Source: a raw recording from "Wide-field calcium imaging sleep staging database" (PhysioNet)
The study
A collection of GCaMP recordings from 12 mice at 16.81 Hz, in 10 s epochs that the authors scored as wake, NREM, REM or artefact. As its name indicates, it is a resource for sleep staging from wide-field calcium imaging.

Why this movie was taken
It is one minute of one recording of mouse Ms9, excerpted to hold a change of state if there was one; it was not chosen for what it shows and may be uneventful. Live wide-field GCaMP imaging of the whole dorsal cortex, as processed by the authors; single cells are not resolved. One panel, front of the brain apparently up, black outside the brain. Mid-grey is baseline, white +3.0%, black -3.0%, with one contrast throughout. Authors' scores: NREM sleep for 0-30 s, REM sleep for 30-60 s. No stimulus is stated. There are 504 frames over 60 s (about 0.12 s each), each the mean of 2, enlarged 4-fold; the file check finds only about 252 distinct. Scale not recorded. The whole-brain mean appears to have been removed, so shared slow waves are hidden and regions can look opposed. The exact GCaMP variant and mouse line are not given.

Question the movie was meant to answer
Does the spatial pattern or timing of cortical calcium signals differ between epochs scored as different states, and if so, how?

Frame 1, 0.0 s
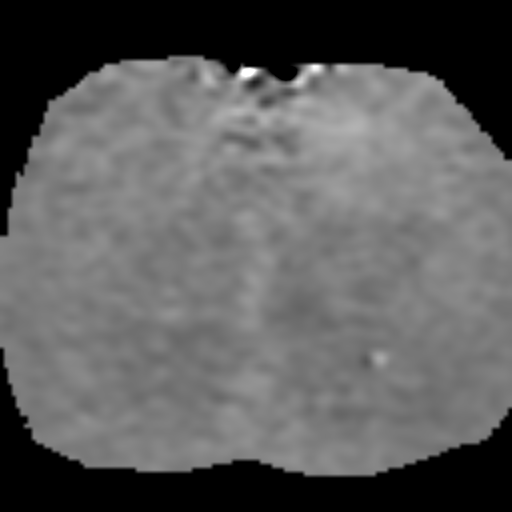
The mouse's two cortical hemispheres lie on either side of the midline, with frontal and motor areas at the front, somatosensory cortex at the sides, and retrosplenial and visual areas toward the back. GCaMP brightens when calcium enters active cells, so each point pools the spiking and synaptic activity of many cells and their processes, mostly in superficial layers. In NREM sleep, cortical and thalamic neurons typically alternate between shared firing and silence, producing slow waves. In REM, cholinergic drive usually suppresses these waves, and other mouse imaging work reports raised retrosplenial activity. The recording asks whether such a change in pattern or timing accompanies the scored NREM-to-REM transition at 30 s.

The cortex is now scored as NREM, and most areas sit near baseline relative to one another. Frontal cortex of one hemisphere is slightly more active, while parts of the posterior-medial cortex are slightly lower. Because the whole-brain mean appears to have been removed, this flatness could conceal a strong shared up or down state. The sharp paired rises and falls at the frontal midline, and the small posterior spot, probably reflect vessels or slight brain movement rather than local firing. One frame cannot confirm the sleep state.

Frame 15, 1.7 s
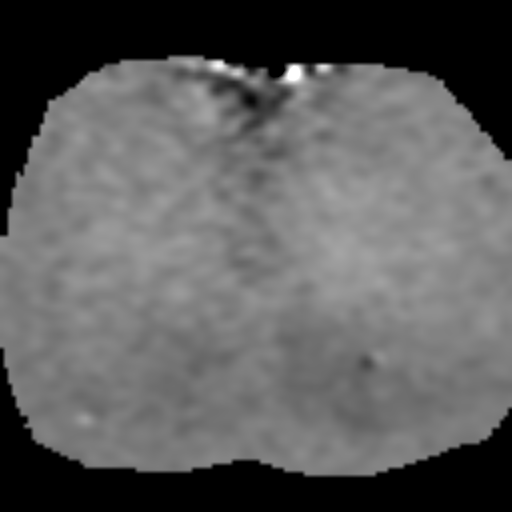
The cortex, still in scored NREM, develops a clear front-back opposition in under a second. Frontolateral cortex of one hemisphere is raised at 1.0 s. By 1.7 s the raised zone lies in central and lateral cortex, probably somatosensory and motor, about 0.3-0.5% above the brain-wide average on both sides, while posterior cortex has fallen by 0.3-0.4%, slightly more in one hemisphere. Such broad, bilateral differences would fit neurons in front firing more than those behind during part of a slow wave, with callosal or shared thalamic input pairing the hemispheres. One brief shift cannot show a travelling wave, and mean removal makes the opposition partly arithmetic.

The midline offers a tentative hint of the hidden shared activity. It is slightly high at 0.6 s and low at 1.7 s. The large venous sinus there contains no neurons, so removing the mean could make it fall when the whole cortex becomes active together; blood-volume change or movement could do the same. The frontal midline changes erratically, and the small posterior spot reverses from bright to dark, supporting the earlier vessel or movement reading.

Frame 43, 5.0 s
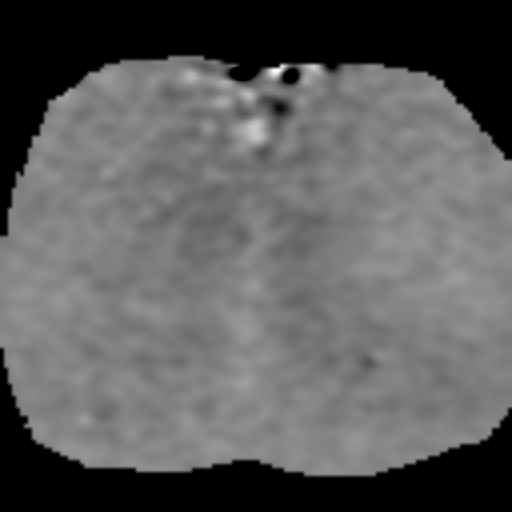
The cortex stays in scored NREM and repeatedly tips its activity between front and back. Frontal cortex rises on both sides at 2.9 s, about 0.3% above the brain-wide average, while posterior cortex is about 0.4% below it. The balance relaxes by 3.6 s, and near 4.0-4.2 s central cortex is slightly raised while frontal cortex is low. By 4.5 s frontal cortex is up again, more in one hemisphere, with medial and posterior cortex low. Matching areas of the two hemispheres change together within one frame, as callosal and shared thalamic input would allow.

These swings, roughly one to one and a half seconds apart, would fit frontal and posterior populations entering slow-wave up states at different times. In other mice, NREM cortex also alternates briefly between a posterior-active and a sensorimotor-active pattern (PMC9653484). Mean removal forces some of the opposition, but it does not force the two hemispheres to agree.

By 5.0 s the midline is faintly higher than the cortex on either side, the reverse of 1.7 s. This would fit the sinus appearing high when shared cortical activity falls, though blood volume or movement remains possible. The frontal midline still changes erratically.

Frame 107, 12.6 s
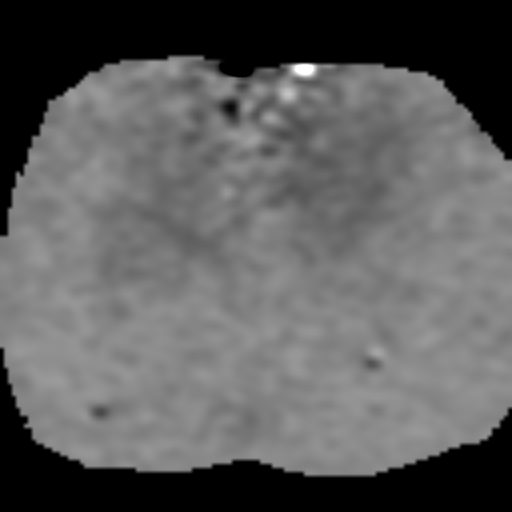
The cortex, still scored NREM, now changes on two timescales. Central cortex, probably medial motor and limb somatosensory, sinks slowly on both sides, reaching about 0.45% below the brain-wide average near 9 s and staying low. Over this slow lull, frontal and posterior cortex trade places about once a second. Frontal cortex is low and posterior cortex raised at 5.2-5.4 s; frontal cortex is raised on both sides at 8.5-8.9 s; posterior cortex rises at 10.7 s, falls by 11.4 s, and is slightly raised again at 12.6 s, when frontal and motor cortex is low.

The fast exchange suits slow waves whose up states come at different times in frontal and posterior networks. The slower central lull more likely reflects lasting lower excitability or blood-volume change than one down state. Posterior areas of the two hemispheres mostly move together, but one hemisphere's frontal cortex swings further, dipping almost alone at 7.4 and 8.0 s and more strongly at 12.6 s. Its local network may be more excitable, or better labelled.

Mean removal exaggerates the opposition. The midline usually stays above the cortex beside it but also moves with the posterior swings, so it is a poor guide to individual hidden waves.

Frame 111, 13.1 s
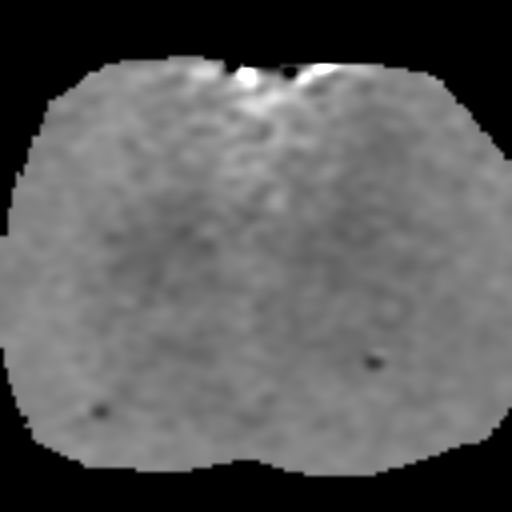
The cortex, still in scored NREM, reverses its front-back balance within half a second. At 12.6 s frontal and motor cortex is low on both sides, more in one hemisphere, and posterior cortex is about 0.2% above the brain-wide average. By 13.0-13.1 s the front of both hemispheres is back at or above that average, and posterior-medial cortex has dropped about 0.3% below it. Central cortex, probably limb somatosensory and adjoining motor areas, stays low throughout, as it has been for several seconds.

The lull therefore seems to slide backward because its front edge recovers while posterior cortex joins it. These two changes happen together, within the time between frames, so frontal and posterior networks trading places over a lasting central lull fits at least as well as a travelling down state. Staggered cortical or thalamic input could produce either. With the mean removed, areas joining a shared up state at different times could also look like this.

The frontal-midline brightening around 13.0 s is brief and mottled, so vessels or movement remain likelier than local firing.

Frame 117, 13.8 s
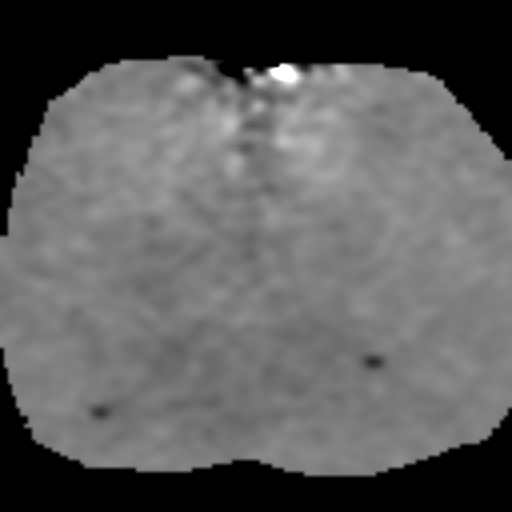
The cortex, still in scored NREM, completes a recovery that runs from frontal to central areas while posterior cortex stays behind. Frontal cortex is already above the brain-wide average at 13.2 s in one hemisphere and reaches it more slowly in the other, where the lull still spans frontal to posterior cortex at 13.3-13.4 s. Central cortex climbs from about 0.4% below the average toward baseline between 13.3 and 13.8 s. Posterior-medial cortex, probably retrosplenial and medial visual, remains 0.2-0.4% low and is still fully low at 13.8 s, when medial frontal and motor cortex is raised on both sides.

The front recovers first and the centre about half a second later, an order that would fit one slow wave ending from front to back, as slow waves often run in other NREM recordings. Posterior cortex, however, entered its lull as the front recovered, so separate frontal and posterior cycles could give the same picture, and mean removal adds to the opposition.

The midline loses its slight elevation over its flanks by 13.8 s. That could reflect a shared up state hidden by mean removal, but the change is close to the noise, and vessels or movement are as plausible.

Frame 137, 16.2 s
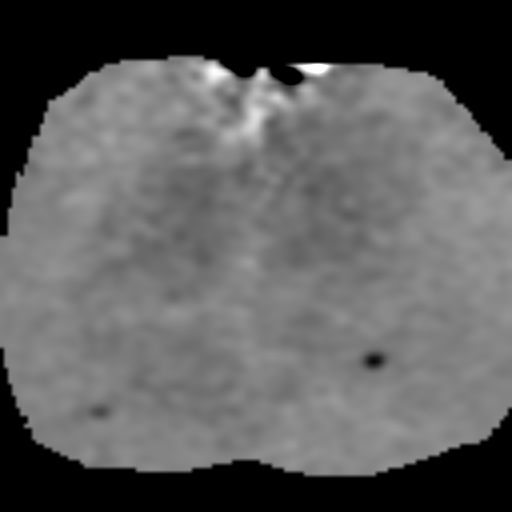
The cortex, still in scored NREM, first lets lateral cortex of one hemisphere become active and then drops both central areas together. The posterior-medial lull lingers past 14.2 s. From 14.6 to 15.5 s a band over lateral and central cortex, probably somatosensory, is about 0.4-0.5% above the brain-wide average in one hemisphere, reaching faintly across to the other near 15.1 s, while frontal cortex is slightly low on both sides. Between 15.4 and 15.6 s central cortex, probably medial motor and limb somatosensory, then falls by about 0.4-0.5% in both hemispheres at once, and by 15.8 s the frontal and lateral cortex around it is raised. The central lull persists at 16.2 s.

A fall this fast and this symmetrical suits local networks entering a down state together, through callosal or shared thalamic input. It comes about three seconds after the previous lull, but two episodes do not establish a rhythm. No clear one-sided frontal dip leads it, and posterior cortex only dips alongside it at 15.7-15.9 s, so nothing here shows travel. Mean removal leaves open how much central firing falls and how much frontal and lateral firing rises.

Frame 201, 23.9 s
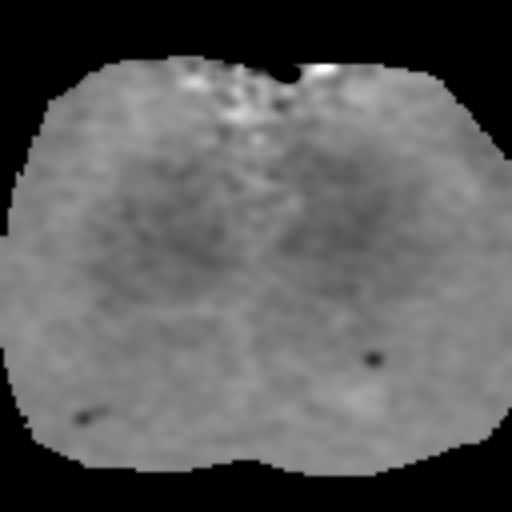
The cortex, still in scored NREM, holds two long central lulls, probably in medial motor and limb somatosensory cortex, each paired across the midline. The first deepens to about 0.7-0.9% below the brain-wide average near 18.2 s, when frontal cortex of one hemisphere is relatively active, and eases to about 0.2% by 20 s. The second builds from 21 s and reaches 0.7-1.0% at 23.7 s. Each fluctuates without returning to baseline. Single down states usually last only a fraction of a second, so these lulls probably reflect slower loss of excitability or blood-volume change, with brief slow waves on top.

One such brief event stands out. At 23.2 s the frontal cortex of the wider-swinging hemisphere plunges by over half a percent, the other side dips less and a frame later, and posterior cortex rises about 0.3% on both sides; frontal cortex has recovered by 23.6 s. That is a plausible local frontal down state. Low sensorimotor with raised posterior activity also matches a pattern that appears transiently in NREM in other mice (PMC9653484).

A one-sided frontal dip at 21.3-21.7 s precedes the deepening of the second lull, but the sharper dip at 23.2 s falls inside it, so no fixed frontal-first order is shown. With the mean removed, stronger activity elsewhere could look the same.

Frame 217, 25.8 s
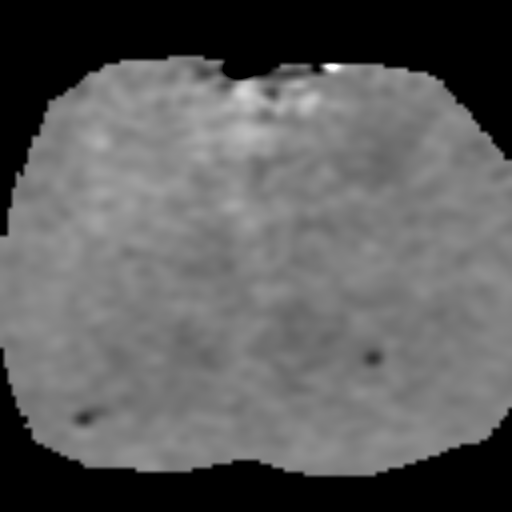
The cortex, still in scored NREM, comes out of its paired central lull, more completely in one hemisphere than in the other. Medial motor and limb somatosensory areas stay 0.5-0.7% below the brain-wide average from 23.9 to 24.5 s, with posterior cortex slightly raised in one hemisphere. Both sides begin to recover together at about 24.5 s, as callosal or shared thalamic input would allow. One reaches baseline by 25.1 s and slightly exceeds it by 25.8 s; the wider-swinging side stalls about 0.25% low. The lull fades in place, and although faint posterior-medial dips, probably retrosplenial and medial visual, appear on both sides by 25.2-25.7 s, nothing here suggests a backward-travelling wave.

The lull's persistence in closely spaced samples suggests one sustained episode. Slow GCaMP decay may outlast the neuronal silence, and blood volume may contribute: a fine, vessel-like branch crosses the lull at 24.2 s, consistent with weak GCaMP change over a pial vessel or with a vascular signal.

Frontal cortex splits between the hemispheres, low in the wider-swinging one from 25.2 to 25.8 s while the other is raised by about 0.3%. The two frontal networks can thus part company as the central lull clears.

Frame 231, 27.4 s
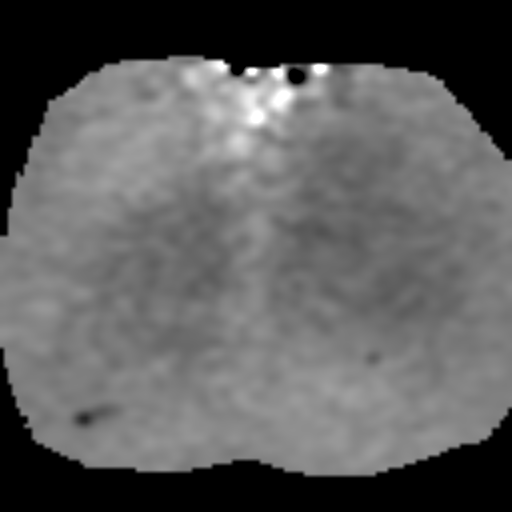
The cortex, still in scored NREM, begins a posterior rise in one hemisphere while its central areas slip into another lull. Posterior cortex, probably retrosplenial and medial visual, climbs in the wider-swinging hemisphere from about 0.25% below the brain-wide average at 25.7 s to 0.3% above it by 26.8 s, and stays there; the other side only reaches the average. Central cortex, probably medial motor and limb somatosensory, declines unevenly over the same seconds. It dips for a single frame at 26.0 s, rebounds by 26.2 s, and then sinks to about 0.45% low in one hemisphere and 0.65% in the other by 27.4 s.

The brief dip at 26.0 s follows a frontal dip in the wider-swinging hemisphere by one frame and could be a small local down state, but the later fluctuations are near the noise, so repeated frontal-to-central cycles cannot be claimed. The steadier trend is a growing posterior-active, sensorimotor-low pattern. In other mice this pattern becomes more frequent in the 20 s before REM (PMC9653484), although it also occurs in ordinary NREM, and mean removal links the two halves of it.

The frontal cortex of the other hemisphere is raised by about 0.5% at 27.4 s. The midline brightens too, but its mottled frontal part remains suspect for vessels or movement.

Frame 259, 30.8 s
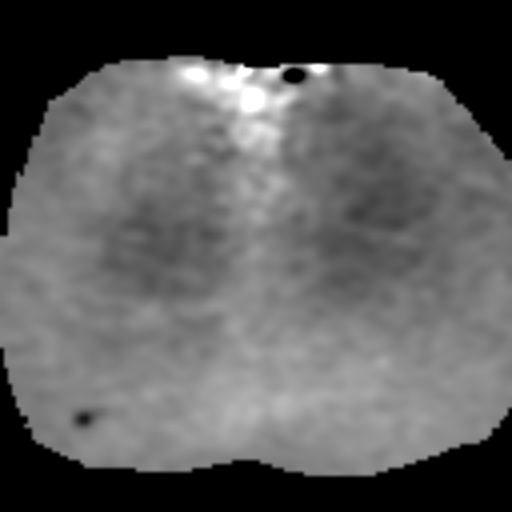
The cortex moves toward its REM pattern gradually and crosses the scored boundary at 30 s without an abrupt change there. Posterior cortex, probably retrosplenial and medial visual, is already about 0.3% above the brain-wide average in one hemisphere from 27.4 s and 0.4% by 29.5 s; the other side rises more slowly, to about 0.15-0.2%, and then climbs steeply from 30.6 s to join it. The paired lull in medial motor and limb somatosensory cortex is compact at 28.0 s, eases briefly near 29.1 s, chiefly in one hemisphere, and deepens to almost 1% on both sides by 30.5 s. By 30.8 s it extends forward into frontal and motor cortex of the wider-swinging hemisphere.

This ramp fits other mouse recordings in which posterior-active, sensorimotor-low states grow more common over the 20 s before REM, and retrosplenial and visual cortex then dominates REM (PMC9653484). Rising cholinergic drive probably contributes. Mean removal could still make posterior cortex appear active because central cortex falls, although the posterior rise starts in one hemisphere while the central lull is on both. Scores cover 10 s epochs, so the real transition need not fall exactly at 30 s.

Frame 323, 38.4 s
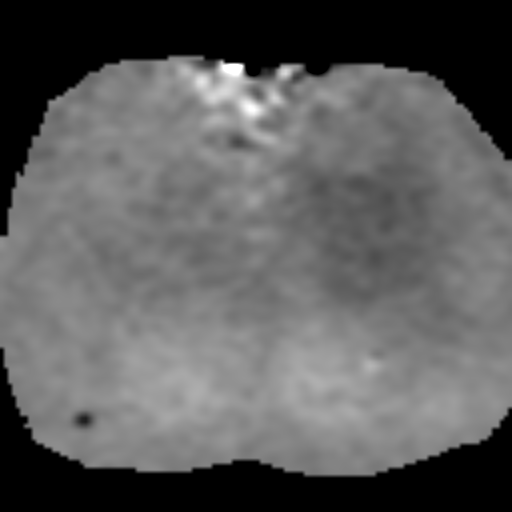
The cortex, now scored as REM, settles into a sustained front-back division. Posterior cortex, probably retrosplenial and visual, stays 0.3-0.8% above the brain-wide average throughout 31-38.4 s, while motor and limb somatosensory cortex stays below it. In other mice REM likewise raises retrosplenial and visual calcium activity and suppresses motor cortex (PMC9653484), and calcium activity in sensorimotor layer 2/3 pyramidal cells drops in REM (PMC8143210). This strengthens the REM reading of the rise around 30 s; cholinergic input probably helps keep posterior networks active.

The division fluctuates over seconds. The central lull is deepest at 31.2 s, over 1% in one hemisphere, and eases in steps; by 38.4 s it is faint in one hemisphere but persists in the wider-swinging one. The posterior rise sags to 0.3% near 34.9 s and recovers, as a broad band at 33.3 s and paired patches beside the midline at 35.9 and 38.4 s, perhaps as medial visual areas vary.

The once-a-second exchange between front and back is now little more than half its early-NREM strength, but it had already shrunk in NREM after 20 s, so its decline does not mark the boundary. Mean removal hides any shared slow waves. REM also raises cortical blood volume in other mouse work (PMC7758068), and leaves open which region truly changed.

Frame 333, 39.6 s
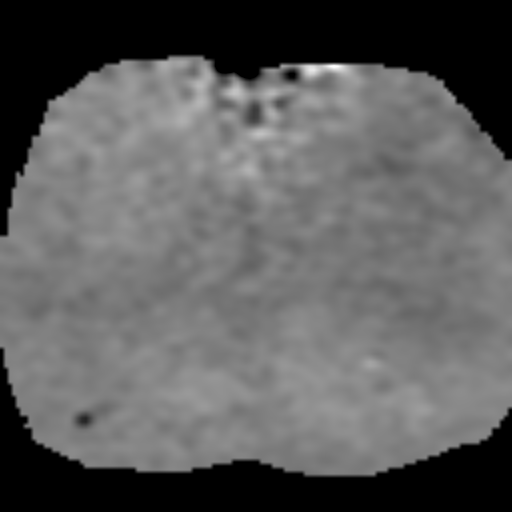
The cortex, still in scored REM, keeps its posterior areas relatively active while the motor-somatosensory lull lets go. In the wider-swinging hemisphere, central cortex climbs from about 0.7% below the brain-wide average at 38.4 s to about 0.2% below it by 39.6 s; the other side goes from about 0.2% low to slightly above baseline. The lull flickers on the way, thinning and shifting sideways at 38.7 s and deepening again for one frame at 38.8 s.

A decline over more than a second suits a slow recovery of excitability, or fading inhibition or blood volume, better than a series of down states. The one-frame deepening is only a few times the noise, so it is weak evidence for a local slow wave. Slow waves can appear in cortex during REM in other mouse work (PMC7758068), and mean removal prevents excluding them here.

The posterior rise, probably retrosplenial and visual, softens in parallel, from about 0.7% to 0.3-0.4%, without disappearing. Motor and posterior networks are thus moving back toward balance together, as expected if one REM drive favoured one and suppressed the other, or if mean removal couples them.

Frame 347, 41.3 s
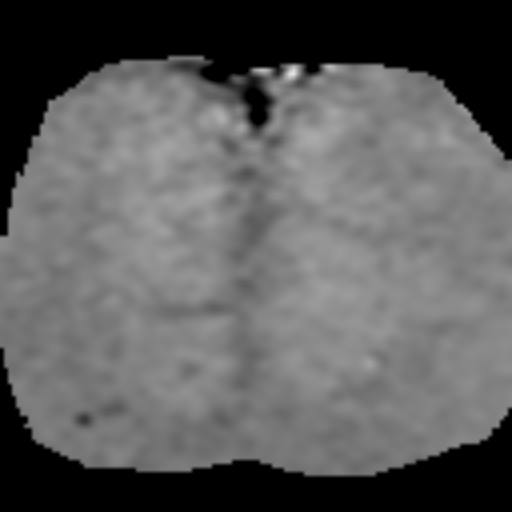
The cortex, still in scored REM, loses its posterior-active bias within about a second. At 39.8 s retrosplenial and medial visual areas briefly regain their paired rise beside the midline. By 40.4 s that rise has fallen to about 0.1-0.2%, and frontal and motor cortex is relatively active, reaching 0.5-0.6% in the hemisphere opposite the wider-swinging one and about 0.2% in the other by 40.7 s. Posterior cortex does not clearly fall below the brain-wide average, so this is a shift of activity forward rather than a mirror-image reversal. REM does not hold posterior cortex steadily above motor cortex here.

By 41.3 s the relative rise spans medial frontal to central cortex on both sides, with lateral edges slightly lower, while the midline and a fine sideways branch stand out dark. Both are probably vessels, which contain no neurons, so a shared cortical calcium rise hidden by mean removal could make them fall together. Vessel dilation, which absorbs more light, could do the same, as blood volume rises in REM in other work (PMC7758068). The frontal midline darkens along with the sinus, so much of its slow change probably shares that cause. Its flicker is no stronger than earlier and gives no sign of a REM twitch.

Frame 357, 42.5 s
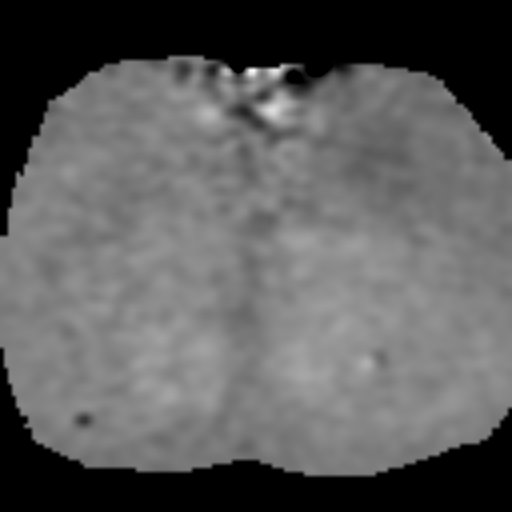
The cortex, still in scored REM, returns to a posterior-active bias about a second after losing it. Medial frontal and central areas stay relatively active through 41.6 s, then fade toward baseline. Retrosplenial and medial visual cortex begins to rise by 41.9 s, earlier in one hemisphere, and reaches about 0.4% above the brain-wide average on both sides by 42.5 s. Frontal-motor cortex of the wider-swinging hemisphere meanwhile falls from near average at 42.0 s to about 0.5% below it by 42.4 s, while the other side only eases back to the average.

Motor and posterior networks thus seem to alternate in REM, perhaps as motor cortex loses excitability while cholinergic drive favours posterior activity. One-sided frontal dips also occurred in NREM, so this is a poor marker of state, and mean removal may exaggerate the opposition.

The fine vessel-like branch and the midline remain darker than the cortex around them through these frames. Their persistence suits vessels standing out against active cortex, or an increase in blood volume, better than a momentary movement.

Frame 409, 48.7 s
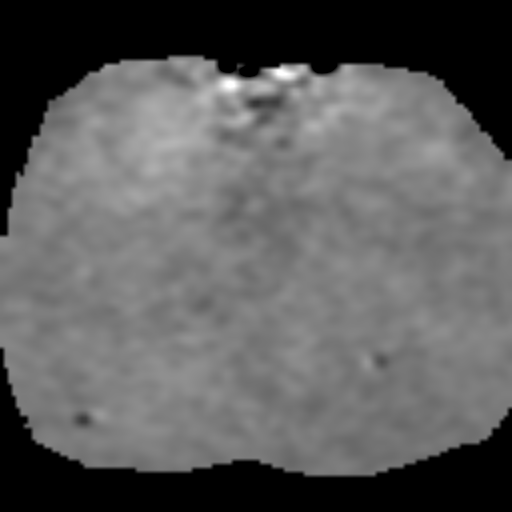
The cortex, still in scored REM, holds a posterior-active bias for about four seconds and then shifts toward the front. From 43.5 to 46.6 s retrosplenial and visual cortex is relatively active on both sides, and medial central cortex joins it, more lastingly in one hemisphere, so the usual paired central lull is absent. The frontal-motor lull instead stays in the wider-swinging hemisphere, 0.5-0.8% below the brain-wide average without a break from about 42.5 to 46.5 s. An unbroken lull of that length is unlikely to be a series of down states; lasting lower excitability on one side, or a vascular change, fits better. It also shows that a one-sided frontal dip need not recruit the other hemisphere.

From about 46.7 s the opposite frontal cortex rises as the lull eases and the posterior rise falls, first in one hemisphere. By 48.7 s frontal cortex is about 0.7% above the average on that side and only about 0.1% on the other, again with the opposite side leading, as at 40.4 s.

The midline and vessel-like branch look dark during the posterior rise and fade with it over several seconds. That slow course makes blood-volume change plausible, though shared calcium activity hidden by mean removal remains possible.

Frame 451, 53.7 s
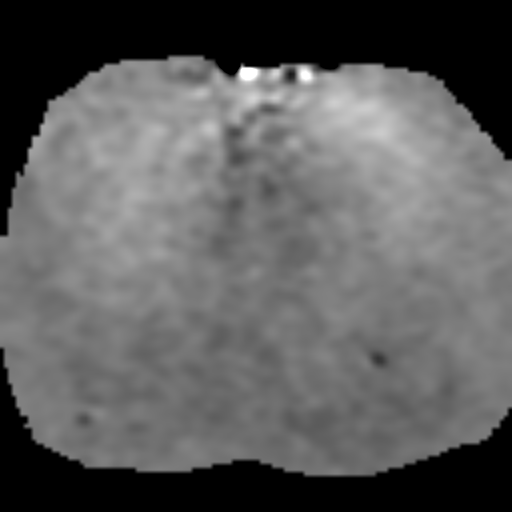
The cortex, still in scored REM, keeps a frontal-lateral bias for about five seconds, far longer than the brief one near 41 s. Frontal and lateral motor-somatosensory cortex is 0.4-0.8% above the brain-wide average throughout in one hemisphere, while the wider-swinging side stays close to average until about 51.5 s, climbs from 52.3 s and has the strongest rise at 53.7 s. Medial motor and limb areas become low beside the midline from 51.2 s. Retrosplenial and visual cortex slips below the average from about 51 s on both sides and is about 0.3% low by 53.7 s.

This sensorimotor-active, posterior-low pattern is unexpected for REM. In other mice it is rare in REM but common in wakefulness and around brief arousals from NREM (PMC9653484). REM twitches or a brief arousal inside the scored epoch are therefore possible, but no body or muscle signal is available to test them. Mean removal could itself lower posterior cortex as frontal cortex rises.

The medial lull hugs the midline sinus, so increased blood volume may deepen it.

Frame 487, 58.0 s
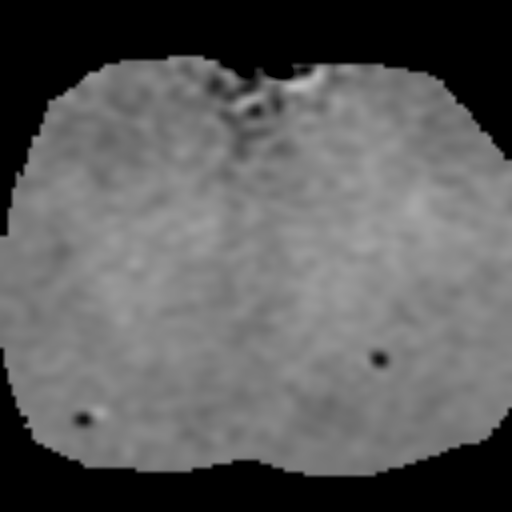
The cortex, still in scored REM, sustains its motor activity in bursts that become one-sided. In the wider-swinging hemisphere, frontal-motor cortex peaks about 1% above the brain-wide average near 54.2, 55.2 and 56.8 s and eases to half that or a little more between peaks. Posterior visual and retrosplenial cortex is about 0.5% low on both sides from 54.6 to 55.4 s. The opposite frontal cortex matches the first peaks at 0.7% but then falls away, dropping slightly below average by 57.7 s. Central motor and somatosensory cortex rises on both sides near 57.0-57.4 s, while the frontal burst continues, and a slight central rise remains at 58.0 s.

Bursts of motor-network firing, with callosal links recruiting the other side less and less, could produce this. The central rise joins the frontal one rather than clearly succeeding it, so activity spreading backward is only a possibility. The wider-swinging hemisphere's asymmetry is evidently larger swings both ways rather than constant suppression.

Central cortex, often low earlier, is now raised, again showing that REM has no fixed map here. The posterior spots darken gradually; they sit in the same places in this mouse's other recordings, so fixed marks seen through slight displacement or vascular change are likelier than neuronal activity.

